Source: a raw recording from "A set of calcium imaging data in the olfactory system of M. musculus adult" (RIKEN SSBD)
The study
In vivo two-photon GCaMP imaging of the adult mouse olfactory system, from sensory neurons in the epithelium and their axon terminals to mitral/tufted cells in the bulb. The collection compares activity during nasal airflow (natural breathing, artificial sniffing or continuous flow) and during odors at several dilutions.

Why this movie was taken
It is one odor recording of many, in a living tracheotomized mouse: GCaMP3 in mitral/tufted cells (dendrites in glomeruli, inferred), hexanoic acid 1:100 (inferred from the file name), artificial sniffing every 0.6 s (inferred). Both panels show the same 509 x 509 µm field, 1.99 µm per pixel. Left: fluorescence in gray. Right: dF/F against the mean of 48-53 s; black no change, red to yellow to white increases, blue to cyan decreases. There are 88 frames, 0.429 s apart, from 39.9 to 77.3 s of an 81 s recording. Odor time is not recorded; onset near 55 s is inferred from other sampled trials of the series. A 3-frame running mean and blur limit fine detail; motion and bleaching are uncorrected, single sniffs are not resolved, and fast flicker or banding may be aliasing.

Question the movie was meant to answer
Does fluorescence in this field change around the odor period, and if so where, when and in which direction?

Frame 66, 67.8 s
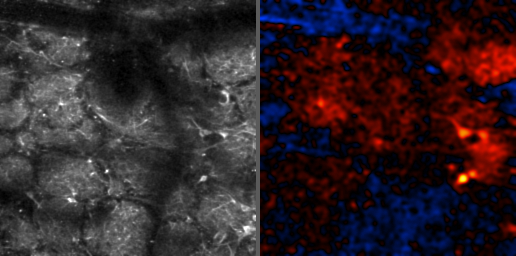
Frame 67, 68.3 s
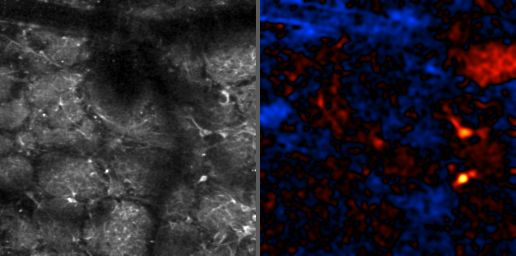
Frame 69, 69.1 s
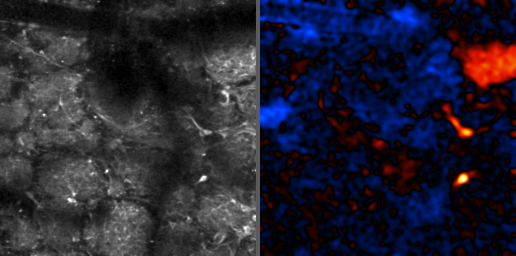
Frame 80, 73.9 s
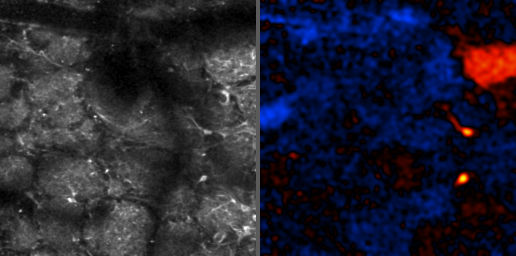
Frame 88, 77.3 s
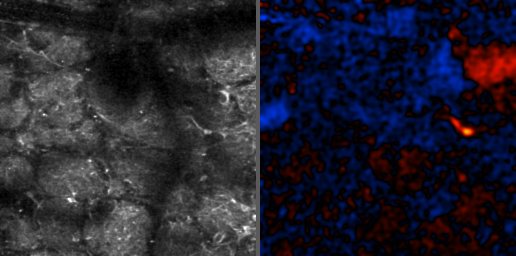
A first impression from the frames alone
One odor-excited glomerulus gains calcium again while the others collapse, then stays active for seconds. The frames show this glomerulus holding about 30% through the later odor period, dipping to about 18% near 68.3 s, rising to 32% by 69.1 s and about 35% by 70-72 s, and still near 20% at 77.3 s. The rise fills a sharply bordered neuropil and the grayscale tufts brighten. Nearby, the strongest glomerulus returns to reference and the narrow glomerulus undershoots. GCaMP3 decay and slow clearance of residual odor do not by themselves predict renewed gain. Per earlier notes, two other hexanoic acid trials of this field show activity here after the collapse. Inferred causes: release from inhibition, recovery of its sensory neurons from strong adaptation or depolarization block, sensory afterdischarge, or a combination of on- and off-responses.

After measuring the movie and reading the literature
One smell-sensing unit stays active after odor
In three of three recordings of one field of a mouse's olfactory bulb, the same cluster of nerve-cell branches keeps a raised calcium signal for about nine seconds after most of its surroundings fall quiet at the presumed end of an odor, but it promptly brightens again in only two and climbs well above its late-odor level straight away in only one.

No test of cause was possible: there is no odor trace, blank air, dilution series, sensory-terminal recording or inhibition block. Odor end, near 67.5 s, is inferred from the collapse of the field.

What is seen: hexanoic acid lights up most of this field near 55 s, and most of it falls quiet at 67-69 s. One sharply bordered glomerulus at the right edge does not. It stays 10-18 pre-odor SD above reference in 3 of 3 trials, with regions chosen from other trials or a fixed disk. In this movie the reader's trace is reproduced: 34% at 66.1 s, 17% at 68.2 s, 35% at 70.8 s, 20% at 76.8 s. Meanwhile the strongest glomerulus drops to -5% and the narrow neighbor to -21% on the gray scale.

Renewed gain is narrower than claimed. A prompt regain from the dip occurs in 2 of 3 trials, and a prompt rise clearly above late-odor level in 1 of 3, not in this movie. Most of the dip here is surrounding glow fading from 22 to 1%; after subtraction the glomerulus goes 33, 28, 49%, and was already recovering during the odor. Trial 4 sags and climbs only by 75 s. Nor is the glomerulus always alone: 5 of 112 field tiles exceed 20% after odor in this movie, four of them in this glomerulus, but 24 of 111 in trial 4. Two cell-like spots also rise here.

Could processing produce it? Running mean and blur smear timing but cannot make a sharp region glow for about 9 s. The excerpt stops at 77.3 s with signal still present, so duration is only a minimum. Drift is at most 0.2 px and a neighboring cell keeps its texture (0.977), though a small focus change is not excluded.

What is untested: strong odor may hold this glomerulus down through inhibition, with release as the odor falls. The neighbors' fall precedes its step by 0.4 to about 2 s, but smoothing spans about 1.3 s and trial 4 lacks the prompt step. Non-monotonic glomeruli and release of inhibition at offset are published ideas. Sensory-neuron dynamics could do the same; glutamate input can rise slowly with hexanoic acid. Classical rebound is unsupported because the glomerulus was never below reference.

The nearest paper I opened, PMC13066794, already reports seconds-long glomerular OFF activity in mice. What may be left is one glomerulus active both during and after odor, in one field. The source paper was not readable, and its Fig. S4 may plot it. A new case of a known kind.

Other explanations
Sensory-neuron recovery from adaptation or depolarization block, or sensory afterdischarge: about 30%. For: glutamate imaging on mitral/tufted dendrites shows slow facilitating rises (e.g. hexanoic acid) and slow returns, with pre- and postsynaptic signals highly correlated, so the time course could be inherited from input. Against: iScience states that sensory activity largely ceases at offset. Not testable here.

Slow residual odor on a very sensitive glomerulus, no release: about 15%. It explains persistence in 3 of 3 and trial 4's variability if clearance differs between trials; it does not explain the regain in 2 of 3 unless the dose response is non-monotonic. A full second odor pulse is disfavored: strong and left glomeruli do not re-rise.

Feedback or network afterimage: about 5%, untested.

Optical or display artefact: about 5%. Haze loss explains most of the dip. A 3-frame mean and blur cannot create a signal lasting about 9 s in one sharp region, but limit timing. A small local focus change remains possible.

GCaMP3 decay alone: rejected for trials 6 and 5, where signal increases; it cannot explain trial 4's late climb either.

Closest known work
PMC13066794 (iScience 2026; opened): nearest. Two-photon GCaMP6f imaging of mitral/tufted glomeruli in mice; after odor end some glomeruli are active and ON responders suppressed, for seconds up to the whole interval, with odor timing checked by photoionization detector. Same: mouse mitral/tufted glomerular signals, seconds-long after-odor activity, undershoot of ON glomeruli. Differs: other odors (mouse odors I saw did not include hexanoic acid) and a population result with nearly exclusive ON and OFF sets. Left as new: one glomerulus active in both periods, in one field, and only if that paper has no such mixed glomeruli, which I could not check in its figures. Cites Patterson 2013 on odor afterimages (not opened).

PMC11908152 (bioRxiv 2025; opened): non-monotonic mitral/tufted glomeruli; a possible mechanism, no match for offset terms.

PMC8059884 (eNeuro 2021; opened): glutamate onto mitral/tufted dendrites, slow rises (e.g. hexanoic acid) and slow returns; no regain at offset in passages read.

PMC4219419 (2014; opened): mitral cells occasionally show off-responses, none in almost 1000 external tufted cell-odor pairs; cells, not glomeruli.

PMC3578271 (2013; opened): juxtaglomerular OFF cells confirmed by varying odor duration; somata, transient.

PMC3610170 (2013; opened): awake offset responses can come from sniff bursts; less likely with artificial sniffing (inferred).

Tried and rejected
Duplicate frames, saturation and whole-field drift as causes. Haze as sole cause, with four surrounds at two weights: the after-odor signal survives all, but the gain depends on the choice. 'Left' at weight 1 overstates it because the narrow glomerulus undershoots; in trial 4 'below' at weight 1 gives a loss (45 to 30%), that area being itself active. ROI circularity: retested with ROIs from other trials and a fixed disk; persistence held, regain held in 2 of 3. Rise above late-odor level in this movie: not significant. Uniqueness: rejected for trial 4 and qualified by two cell-like spots in trial 6. Second odor pulse: disfavored. Texture of the glomerulus itself falls to 0.87 during late odor and 0.94 after (baseline correlation); activity or focus could do this, so it does not decide. The 4-14% signal at 39.9 s hints at carry-over or bleaching, unresolved.

